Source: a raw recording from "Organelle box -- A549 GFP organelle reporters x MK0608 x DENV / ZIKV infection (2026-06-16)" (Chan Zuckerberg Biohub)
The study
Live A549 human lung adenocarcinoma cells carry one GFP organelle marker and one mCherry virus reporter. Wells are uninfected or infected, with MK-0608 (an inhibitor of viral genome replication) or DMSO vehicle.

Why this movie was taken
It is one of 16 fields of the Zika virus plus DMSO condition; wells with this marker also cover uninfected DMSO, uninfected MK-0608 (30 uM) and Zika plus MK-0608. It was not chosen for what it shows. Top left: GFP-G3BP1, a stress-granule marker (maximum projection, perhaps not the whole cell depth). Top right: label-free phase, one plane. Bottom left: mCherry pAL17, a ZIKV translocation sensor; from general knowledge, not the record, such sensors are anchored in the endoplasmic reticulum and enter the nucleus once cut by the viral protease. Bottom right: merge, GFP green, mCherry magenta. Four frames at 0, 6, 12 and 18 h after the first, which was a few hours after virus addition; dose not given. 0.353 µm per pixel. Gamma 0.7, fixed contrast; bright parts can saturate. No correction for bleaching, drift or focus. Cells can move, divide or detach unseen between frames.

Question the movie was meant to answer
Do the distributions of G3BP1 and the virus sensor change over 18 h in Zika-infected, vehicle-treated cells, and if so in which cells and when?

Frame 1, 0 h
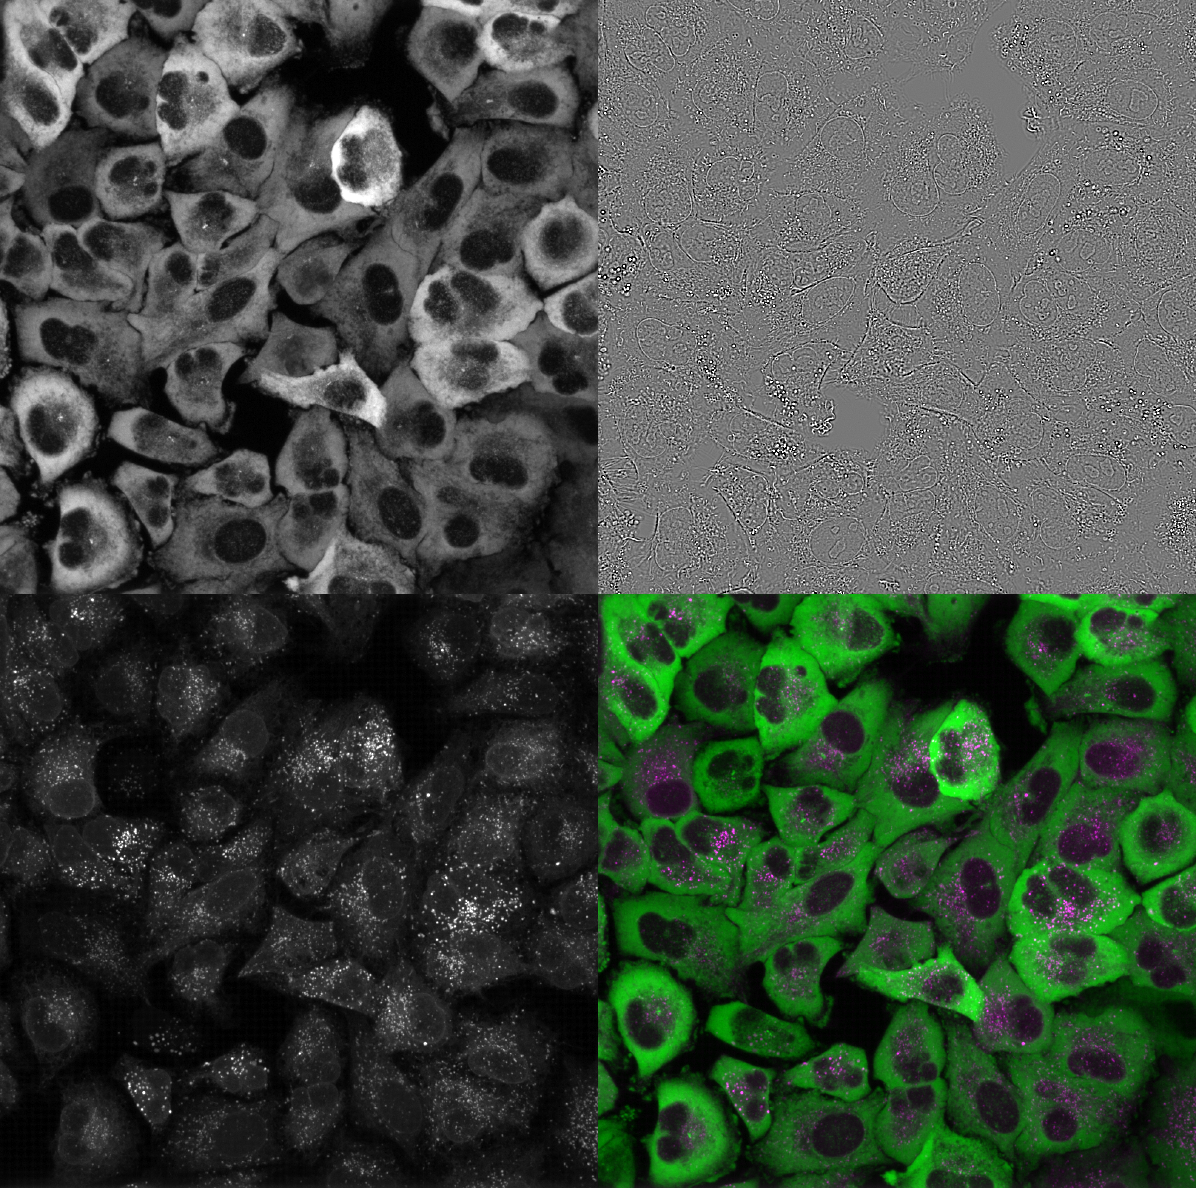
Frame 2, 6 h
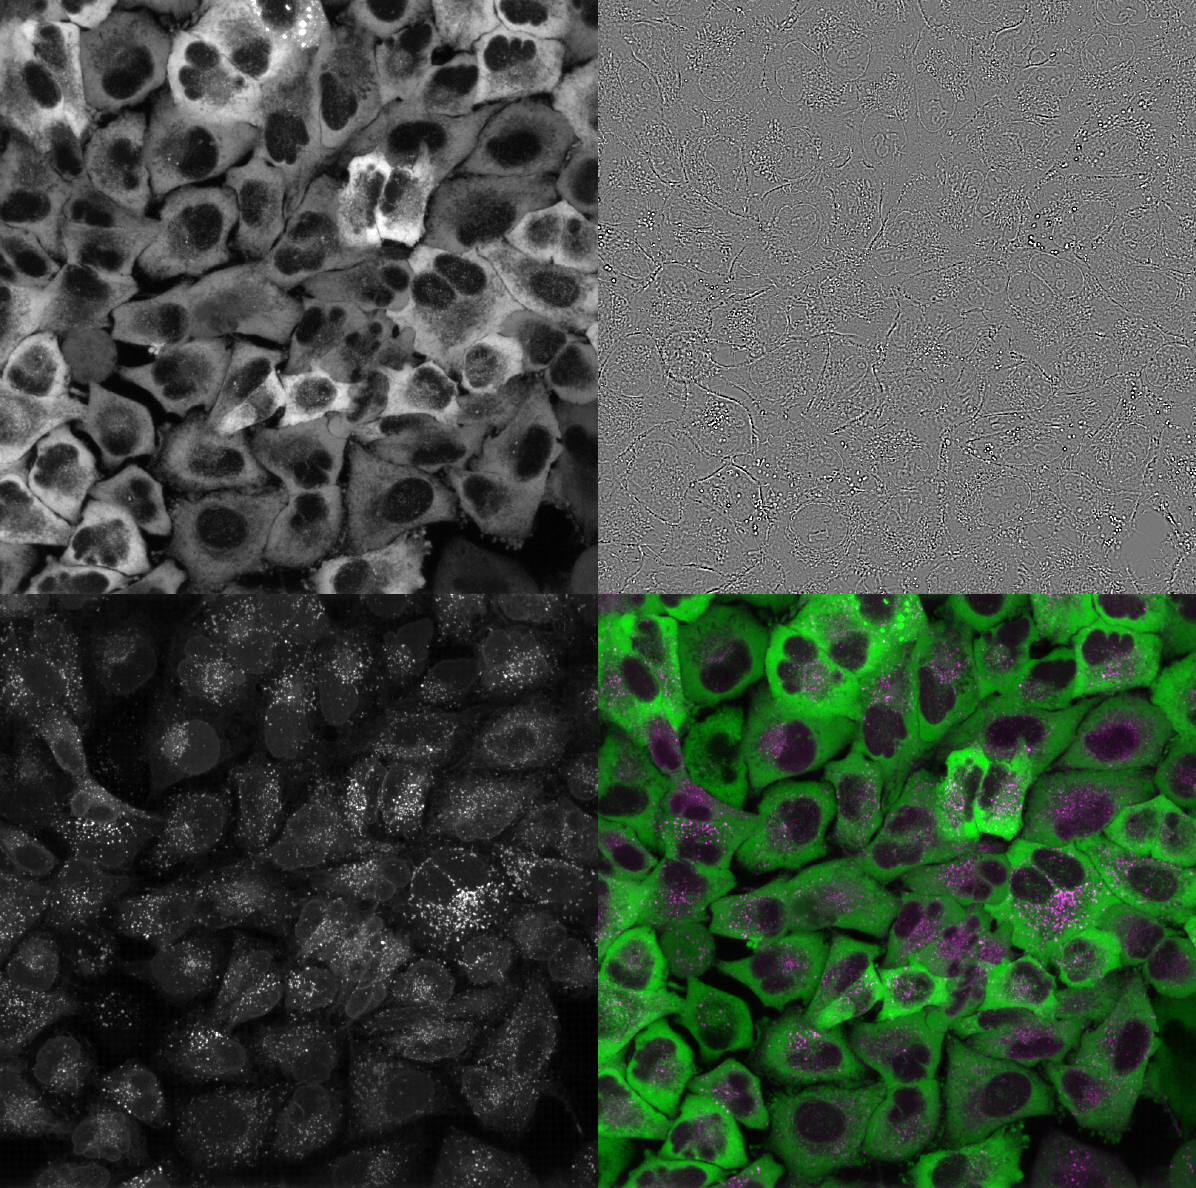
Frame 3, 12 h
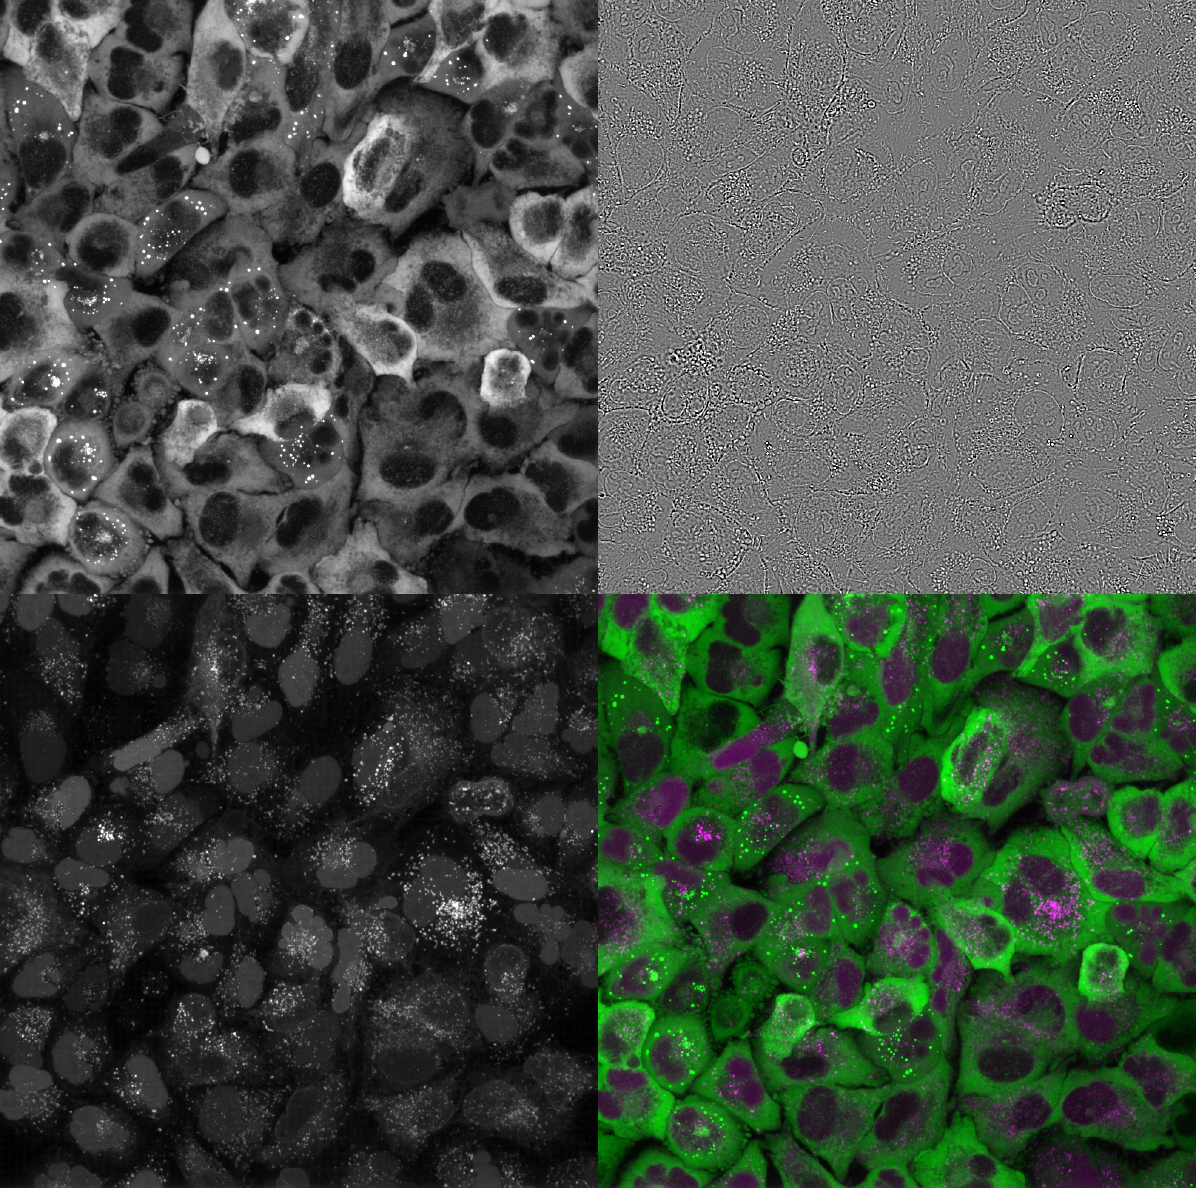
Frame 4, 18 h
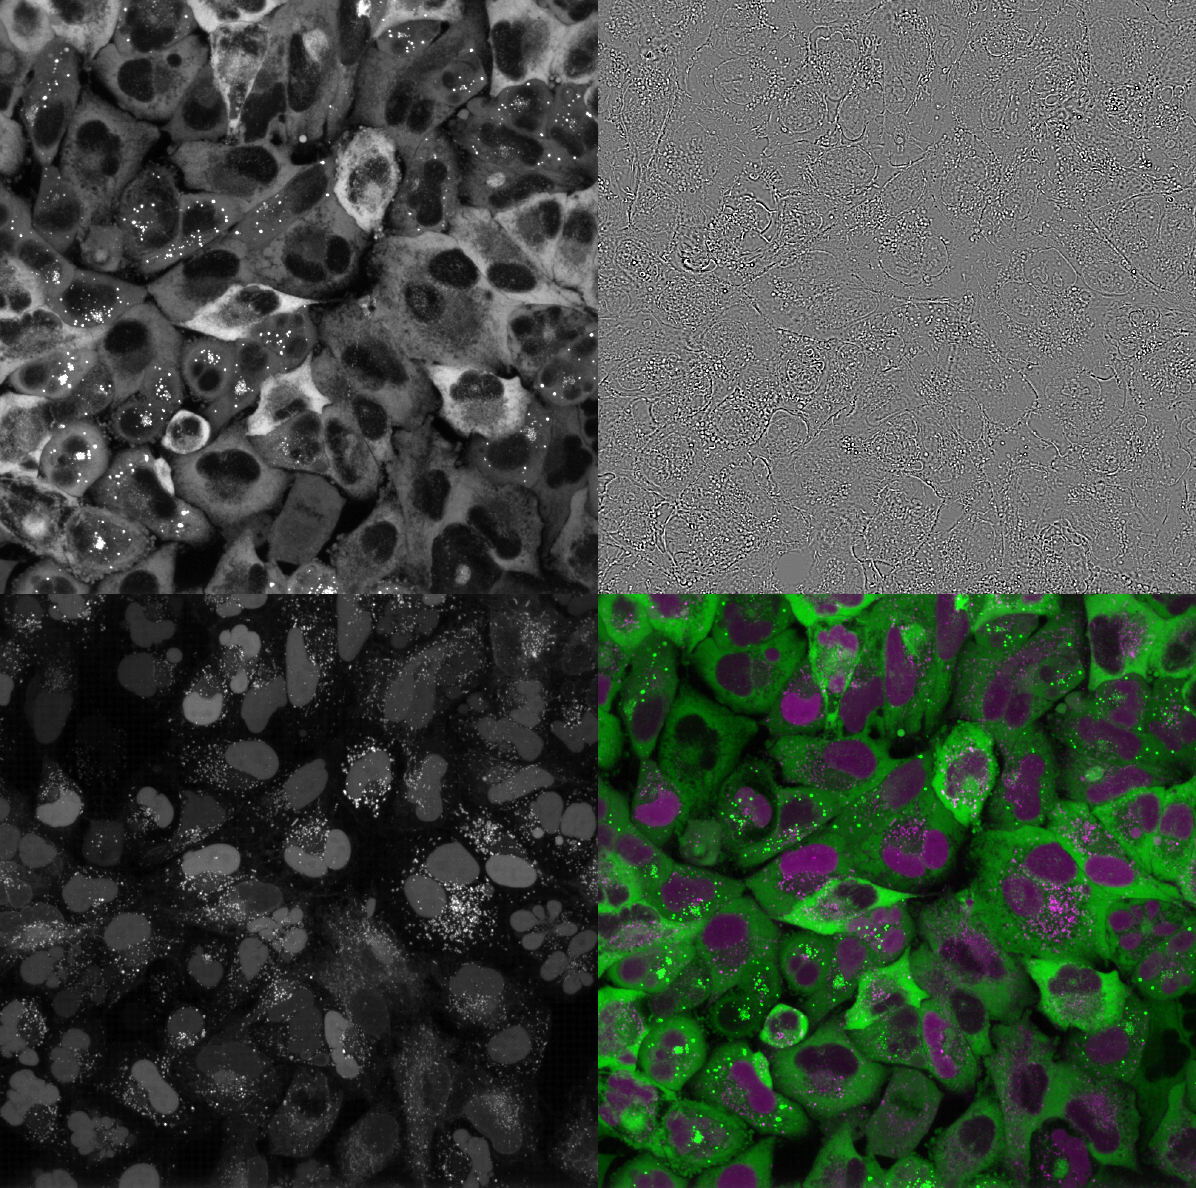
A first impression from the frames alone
Viral protease activity and G3BP1 condensation split into two cell states. Seen: at 12 and 18 h nearly all cells with G3BP1 bodies have sensor-filled nuclei, yet many filled nuclei, including some of the brightest, lie in smooth cytoplasm. The large binucleate cell fills both nuclei progressively and shows no bodies at any sampled time. Known: flaviviruses can block stress granules, while double-stranded RNA can trigger PKR or RNase L. Inference: cells reaching similar cleavage may differ in whether the virus hides or suppresses RNA sensing, or bodies may be transient and missed by 6 h sampling. If so, cleavage is necessary or nearly so for bodies but not sufficient.

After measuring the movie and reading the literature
Infected cells split over forming G3BP1 bodies
In three Zika-infected fields of one well, nuclei lit by the virus sensor are found both in cells that gather the protein G3BP1 into small bodies and in cells that do not, and in a tracked subset the sensor rose more slowly where bodies were already present.

Limits first. Nothing in the movie measures RNase L, PKR or translation, all infected, drug-free fields come from one well, and I did not compare the same nucleus before and after bodies appeared or normalise to total sensor. Cause and mechanism are untested.

The first reader saw two kinds of Zika-infected cell. The split is real in these three fields. Green-only puncta rise from about 60-75 to 280-410 per field and stay near background in two uninfected fields and one MK-0608-treated infected field. At 18 h, 66 of 127 sensor-positive nuclei have bodies nearby and 61 do not; cut-offs shift the numbers but both groups remain. The named binucleate cell fills both nuclei and shows no bodies in four frames.

'Cleavage is necessary or nearly so' is not supported. Of 104 body-scored nuclei, 38 are under threshold. Some in C6_8 are unmistakable, in cells with almost no sensor, but in the main movie the negative body group is not sensor-poor, so that explanation is partial; mis-assignment and a strict threshold may add. Nuclear brightness mixes protease activity, reporter supply and time. 'Brightest nuclei are smooth' holds in two of three fields at 18 h and is reversed in C6_13 at 12 h.

Are the states phases? Of 188 nuclei, 83 were matched from 12 to 18 h. Bodies persisted in 30 of 33. Bodies appeared in 6 of 15 positive smooth nuclei, and also in 19 of 35 negative ones, so sensor filling did not predict them. A variable delay remains possible.

One addition: nuclei with bodies at 12 h gained 0.010 (n=28) by 18 h, against 0.041 (n=32) for smooth ones, starting above 0.07 (p=0.0006; 3 of 3 fields; adjusted -0.027, interval -0.040 to -0.013). Starting above 0.098 it is 0.015 (n=16) against 0.041 (n=15), p=0.07, reversed in C6_8. Exhausted reporter, focus or matching errors could contribute. Maximum projection can misplace neighbours' bodies but cannot create the infected-only rise.

The likely biology is known. A549 cells sensing double-stranded RNA form small RNase L-dependent bodies, reported also in Zika infection. The nearest paper I opened, PMC8177694, shows dengue-positive A549 cells with and without RNase L activity and only small differences in viral protein. Active suppression of bodies by Zika may contribute.

What is left is a live Zika example of a known heterogeneity, plus a provisional slowing of sensor build-up. Ten-minute imaging normalised to total sensor, in RNase L- and PKR-deficient cells, would decide it.

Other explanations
1) Same path, different phase, with variable delay. For: 6/15 positive smooth and 19/35 negative smooth nuclei gained bodies by 18 h. Against only a short fixed delay: 9/15 positive smooth nuclei stayed smooth. Not excluded, about 45%; compatible with the best explanation.

2) Transient bodies missed between frames. Against: 30/33 persist at both samples. Bodies that formed and vanished within one gap are not testable. About 10%.

3) Virus actively blocks bodies in smooth cells (Zika stress-granule suppression). About 10% of Zika-infected Huh7 cells had TIA-1 foci, 1-25% by marker. Not tested here. About 20% as a contributor.

4) Reporter supply, for the slow gain: body cells may have run out of uncut sensor or reached a plateau earlier, with no change in synthesis. Total-sensor normalisation was not run. About 35%. Variable reporter also confounds brightness and 'necessity', but does not make bodies.

5) GFP-G3BP1 overexpression makes bodies. Against: ring GFP body/smooth is 0.18/0.21, 0.16/0.18, 0.19/0.18 at 18 h. About 3%.

6) Projection, focus, saturation, matching. GFP is a maximum projection, so a neighbour's bodies can be assigned to a nucleus; the 16 px ring adds to this, and this could move counts between classes. It cannot make the infected-only rise. Cell rounding or focus could alter apparent nuclear mCherry, and mismatched nuclei could distort gains; neither was excluded. Saturated red pixels are at most 0.04%. About 2% for the bodies, 15% for the slow gain.

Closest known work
Nearest opened: PMC8177694 (opened), dengue in A549. Same: virus-positive cells divide into RNase L-active and inactive, with similar viral RNA and only small decreases in NS3 in active cells. Differs: fixed cells, dengue, GAPDH mRNA loss rather than G3BP1 bodies, no protease sensor or tracking. Left as new: the live Zika pairing, and the provisional slower sensor gain in body cells.

PMC11234502 (review, opened): RLBs form with dengue, Zika and West Nile; A549 rarely form classical stress granules after dsRNA. Differs: no sensor-versus-body comparison per living cell in the passages read. Its reference 71 (RLBs and subgenomic flavivirus RNA), probably the nearest primary paper, was not found by search and not opened, so novelty is not settled.

PMC7008361 (opened in part): RLB identity, A549 live imaging after poly(I:C), 87% of cells forming RLBs. Differs: no virus in the passages read.

PMC13336449 (opened in part): Zika/dengue in A549, RLBs and UCHL3. Differs: fixed, knockout-focused.

PMC6613768 (opened in part): Zika in Huh7, about 10% of infected cells with TIA-1 foci, 1-25% by marker. Differs: cell type, fixed.

PMC9640912 (abstract only): live dengue protease-cleaved reporter. Differs: no G3BP1.

PMC11236161 (abstract only): NS2B-PP1 suppresses stress granules in Zika. Differs: mechanism study.

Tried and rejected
A first loose spot detector counted blebs, nuclear grain and sensor puncta (about 160-240 in uninfected fields); replaced by a stricter green-only detector. With the loose detector positive nuclei leaned towards bodies in most fields (OR 1.0-4.6; main 12 h p=0.025), which the stricter one did not confirm. One run returned nothing. An N/C threshold was unusable. 'Cleavage is necessary for bodies' was rejected as untestable from this reporter. A GFP-level cause was not supported.

Tests needed but not run, with no calls left: gain before and after body onset in the same nucleus (6-12 vs 12-18 h); normalising to total sensor; the same gain in uninfected nuclei; hand checking of all matches and body assignments. Not testable with these data: RNase L or PKR activity, and a second infected well. Left-half localisation was not measured. Counts are nuclei, not cells: lobed and binucleate cells are split, edge nuclei are excluded and many reporter-free nuclei missed. Several cut-offs were tried for the gain and no correction for multiple tests was made.

